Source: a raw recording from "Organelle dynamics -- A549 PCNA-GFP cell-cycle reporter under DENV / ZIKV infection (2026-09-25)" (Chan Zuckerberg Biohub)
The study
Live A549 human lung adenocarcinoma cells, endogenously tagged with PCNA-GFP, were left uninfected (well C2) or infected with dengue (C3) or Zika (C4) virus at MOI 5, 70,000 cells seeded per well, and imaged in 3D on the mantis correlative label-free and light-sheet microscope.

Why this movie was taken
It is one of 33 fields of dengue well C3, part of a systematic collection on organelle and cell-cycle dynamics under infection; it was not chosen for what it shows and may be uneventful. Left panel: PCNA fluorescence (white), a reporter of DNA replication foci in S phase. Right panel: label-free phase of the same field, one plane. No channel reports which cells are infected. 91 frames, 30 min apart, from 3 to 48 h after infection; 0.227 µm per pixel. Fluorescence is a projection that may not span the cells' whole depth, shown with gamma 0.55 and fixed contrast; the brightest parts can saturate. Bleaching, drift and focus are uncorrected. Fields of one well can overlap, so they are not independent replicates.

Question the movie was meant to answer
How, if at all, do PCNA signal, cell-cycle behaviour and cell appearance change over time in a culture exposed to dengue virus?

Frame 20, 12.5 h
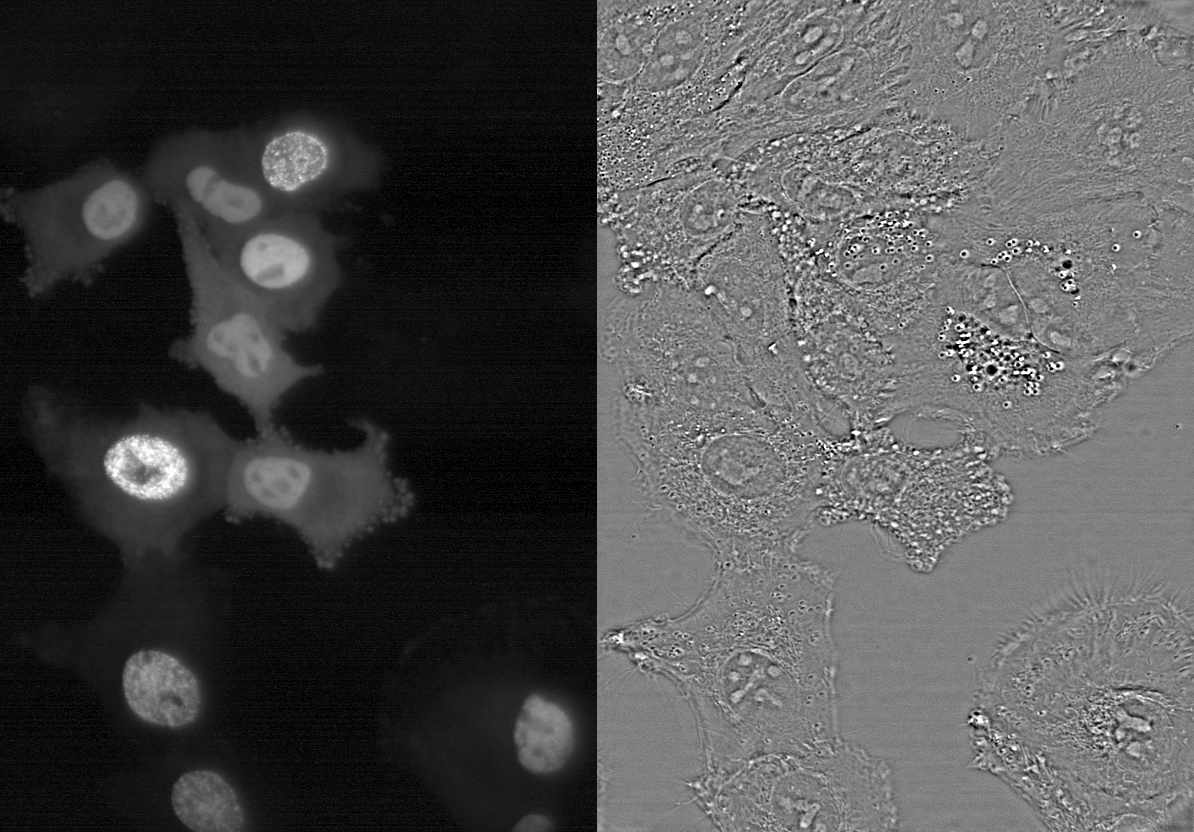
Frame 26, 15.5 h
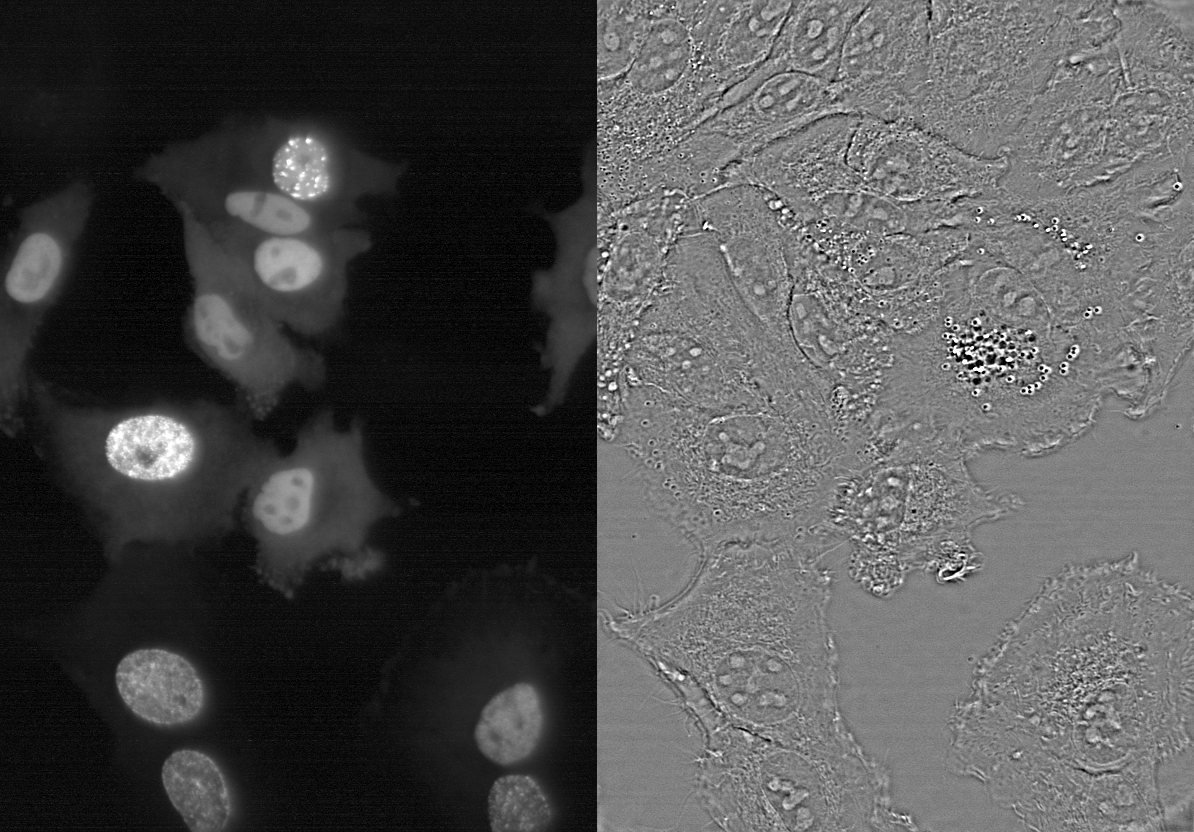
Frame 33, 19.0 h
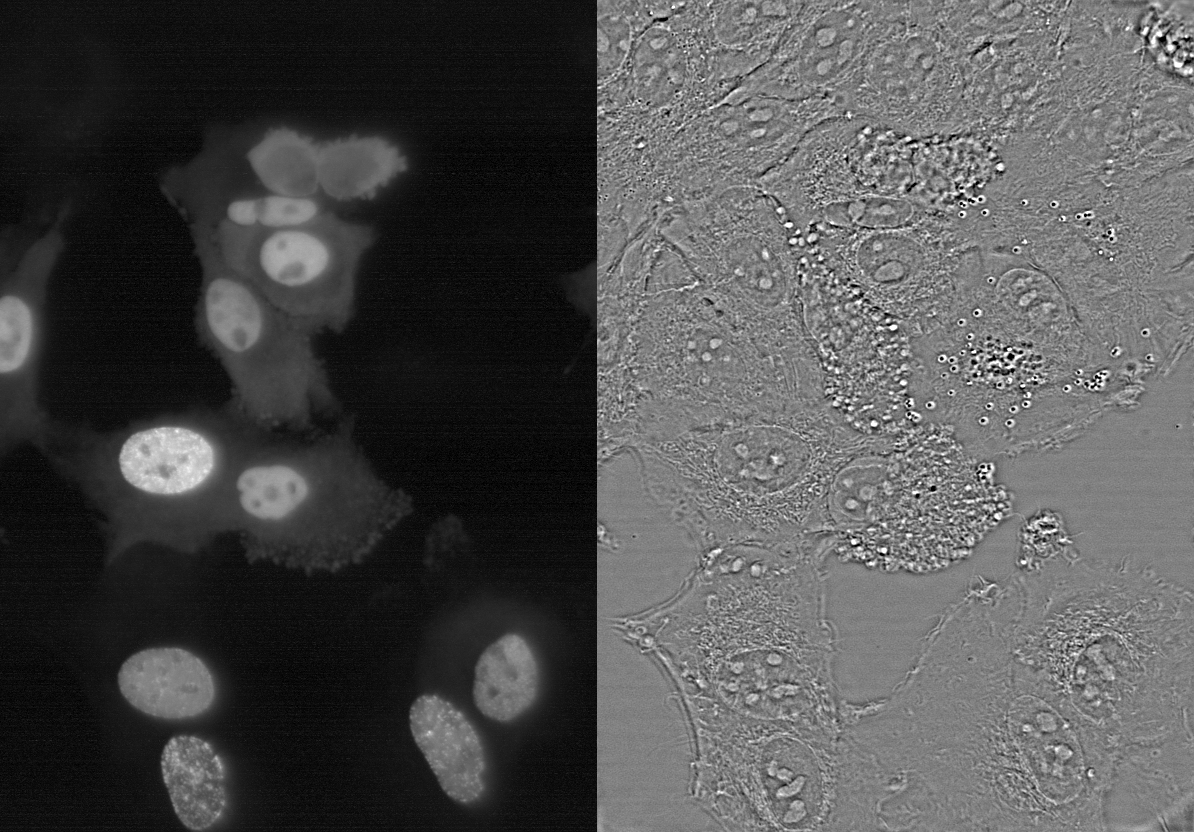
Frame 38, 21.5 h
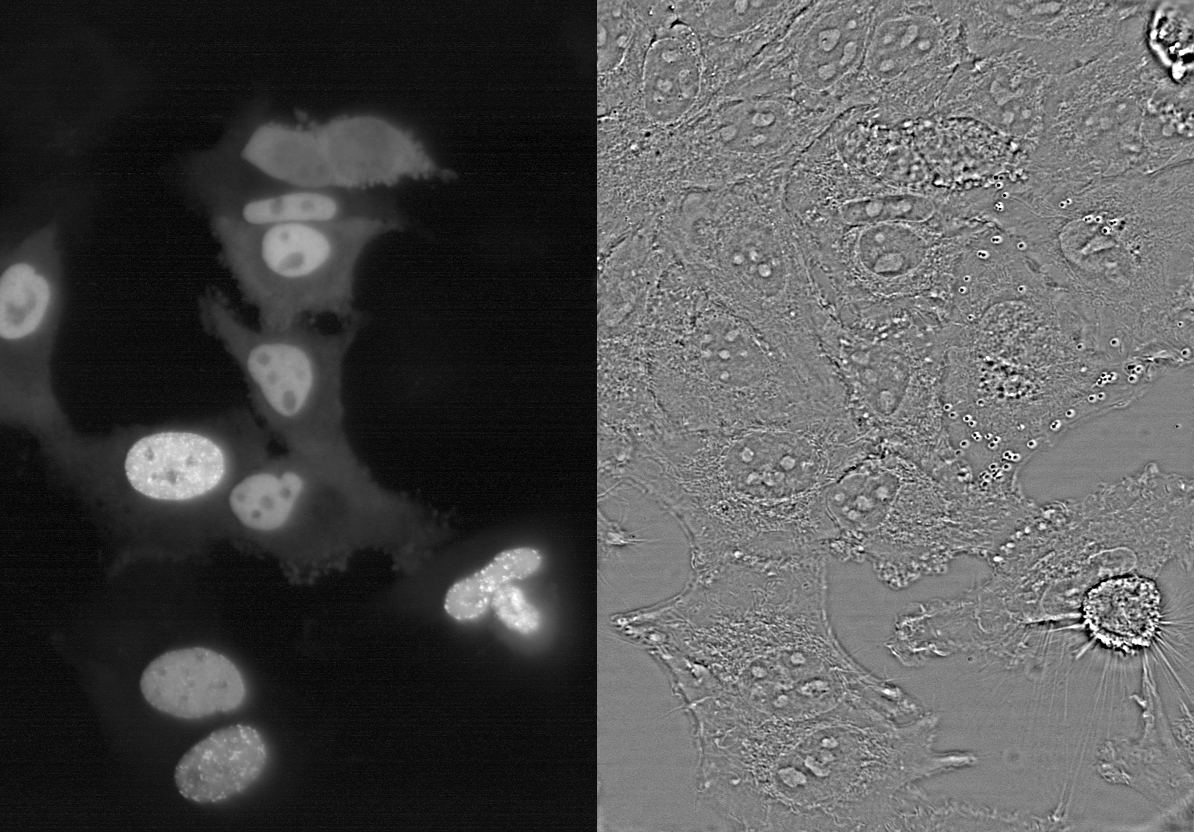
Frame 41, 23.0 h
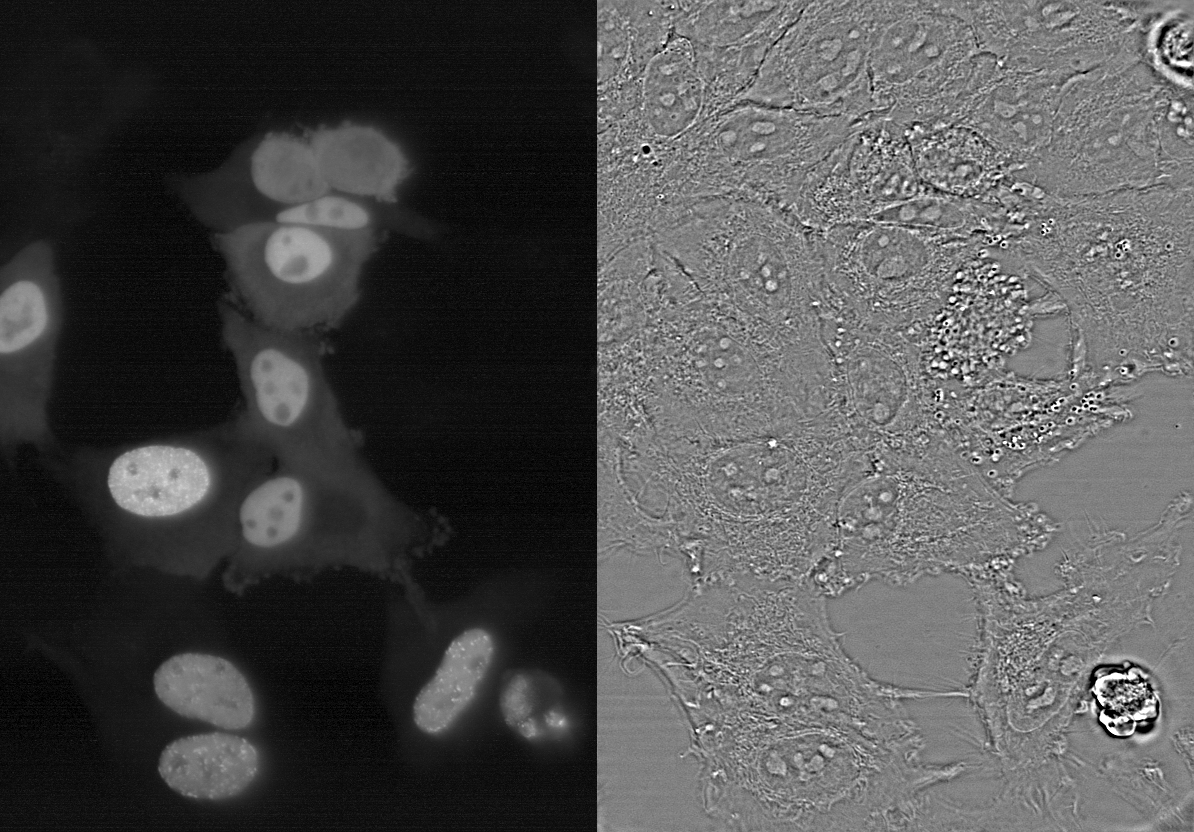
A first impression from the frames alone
G1-like tagged cells stop entering S phase after 10.5 h. Seen: several nuclei gain PCNA foci between 3.5 and 10.5 h, then no tracked nucleus starts S. The two 10.5 h daughters stay focus-free for about 37 h, and the bright smooth nucleus for 43 h, although an equally bright neighbour entered S at 10.5 h. The notes report uninfected daughters entering S 6.5–10.5 h after division, so a block should be evident here by about 21 h. Inference: G1/S arrest or withdrawal from the cycle, perhaps through p21, translation shutdown or infection stress. The phase of the bright nucleus was never proven, and viral status is unmarked.

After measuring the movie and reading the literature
Daughter cells in dengue culture never start replication
In one field of a dengue-exposed culture, 0 of 4 normal-looking labelled daughter cells (two pairs of sisters) started copying their DNA during 17 to 37 hours of following, whereas 20 of 34 daughters in uninfected wells did, 17 of them within about 11 hours; whether these cells were infected, and why they stopped, was not tested.

What cannot be tested here comes first: nothing marks infected cells, DNA content is unknown, p21 and EdU were not measured, and one well per condition was filmed. The cause is therefore untested.

A cell's PCNA gathers into foci only while it copies its DNA, so the time from division to first foci measures how long a daughter waits. In this dengue-well field, 0 of 4 normal-looking tagged daughters, from two divisions, start S. The 10.5 h pair stays smooth for about 36-37 h, one 9.5 h daughter for about 30 h until death, and its sister for about 17 h before it is lost at the edge. A bright nucleus of unknown phase stays smooth for 43.5 h. Neighbours gain clear foci at 9 and 10.5 h, and others show foci until about 26 h in the same frames. Fluorescence is a projection without bleaching correction: fine foci could be missed late, when no live nucleus here serves as a control, but not plausibly before. A cell that came in at the lower edge may have started S after 10.5 h.

In three uninfected fields 20 of 34 daughters enter S, 17 of them at 4.5-11 h. The four daughters should have given 4.3 entries (permutation p about 0.02), but sisters are not independent. Mock cells pause too: 3 of 22 informative daughters had not started by 17.5 h, one of them for at least 28.5 h.

"G1/S arrest" is probably too narrow. Three nuclei that had been in S do not divide afterwards, though only two were followed for long, about 16 and 22 h. The 18 h daughters never rebuild a normal nucleus and cannot be scored. PCNA fell in the two long-lived daughters and the bright nucleus but not in two post-S nuclei. Rounded untagged cells in phase may still divide. In the second dengue field one daughter stays smooth for 28 h, but another cell enters S at 19.5 h. In the Zika field both tracked late daughters start S at about 47 h.

The likeliest reading, about even odds, is infection-associated withdrawal from the cycle before death. Known effects would suffice: A549 infected with dengue lose CDK4, CDK2, CDK1 and cyclin B1 (PMC3966871), and dengue represses host translation (PMC5225315). Spontaneous quiescence of A549 is the chief rival (PMC11876327). What is left as new is only the live single-cell interval, in a handful of cells; the open-access searches found no such measurement. The decisive test is that interval in all 33 fields per well, with endpoint viral antigen, DNA content, p21 and phospho-Rb.

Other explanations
1. Spontaneous p21-type quiescence, independent of virus (about 0.25). For: 3 of 22 informative mock daughters wait beyond 17.5 h; sisters share fate, so the main result is about two independent events; uninfected A549 with tagged PCNA enter a prolonged G0/G1-like state (PMC11876327). Against: both pairs fail, and two post-S cells stay undivided for about 16-22 h.
2. Specific G1/S arrest by virus (about 0.1). For: the long G1. Against: the undivided post-S cells, though only 3.
3. Bystander stress from dying neighbours, interferon, medium or light (about 0.15). Mock cells under the same imaging keep cycling, against light alone; bystander effects are not excluded, and infected versus bystander cells cannot be told apart.
4. Missed foci through projection, focus or bleaching. Unlikely before frame 46, when foci and smooth nuclei are seen in the same frames; less well controlled later.
5. The bright nucleus may be in G2. Its area (about 3000 px) is nearer the daughters (about 3300-3900) than post-S nuclei (about 5500), but DNA content is unknown.

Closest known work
Nearest: PMC3966871 (opened), proteomics of dengue-2-infected A549. CDK1, CDK2, CDK4, cyclin B1 and Aurora A/B fall; the authors suggest a G2/M or M-phase block and cite earlier work with no cell-cycle effect of DENV-2 in Huh-7. Same cell line and virus species. Differs: bulk protein amounts; in the passages read, no live single-cell timing. Left as new: the division-to-S interval in live single cells, here only 4 normal daughters of one field.

PMC5225315 (opened): dengue represses host translation from about 18 h in Huh7, and also in A549. Differs: in the passages read, no cell cycle.

PMC11876327 (opened): uninfected A549 with endogenous PCNA tag shows p21-dependent spontaneous quiescence and a prolonged G0/G1-like state. Same readout, no virus. It is the main rival.

PMC5364389 (not opened): p21-driven arrest in daughters after S-phase damage, no virus.

PMC5133962 and PMC9093132 (not opened): Zika, p53 activation, arrest or mitotic catastrophe in neural progenitors.

PMC3360651 (not opened): RSV matrix protein induces G1 arrest in A549.

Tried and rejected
- Loss of focus: rejected up to frame 46 by same-frame foci.
- Automatic S-onset counts per time window: discarded; they miss clear onsets and can count apoptotic fragments.
- "Mock daughters always enter S by 10.5 h": rejected.
- Late rises in tracks 2, 24 and other2 track 12: nuclear breakdown, not S.
- Re-replication in the lower nuclei at frames 42-46: not supported.
- Limits of the mock data: birth times were read by eye to about 1 h, and durations and some censoring times were entered by hand. One mock S entry (16.5 h, other7 track 8) was seen by eye only and not called by the automatic threshold. Two mock cells were already dividing at frame 1, so their waits are minima.
- The bright nucleolus-free nuclei in the second dengue field were left out: their GFP pattern is abnormal from the start.
- No infection test, DNA content or further fields: not available within the tools and call budget.

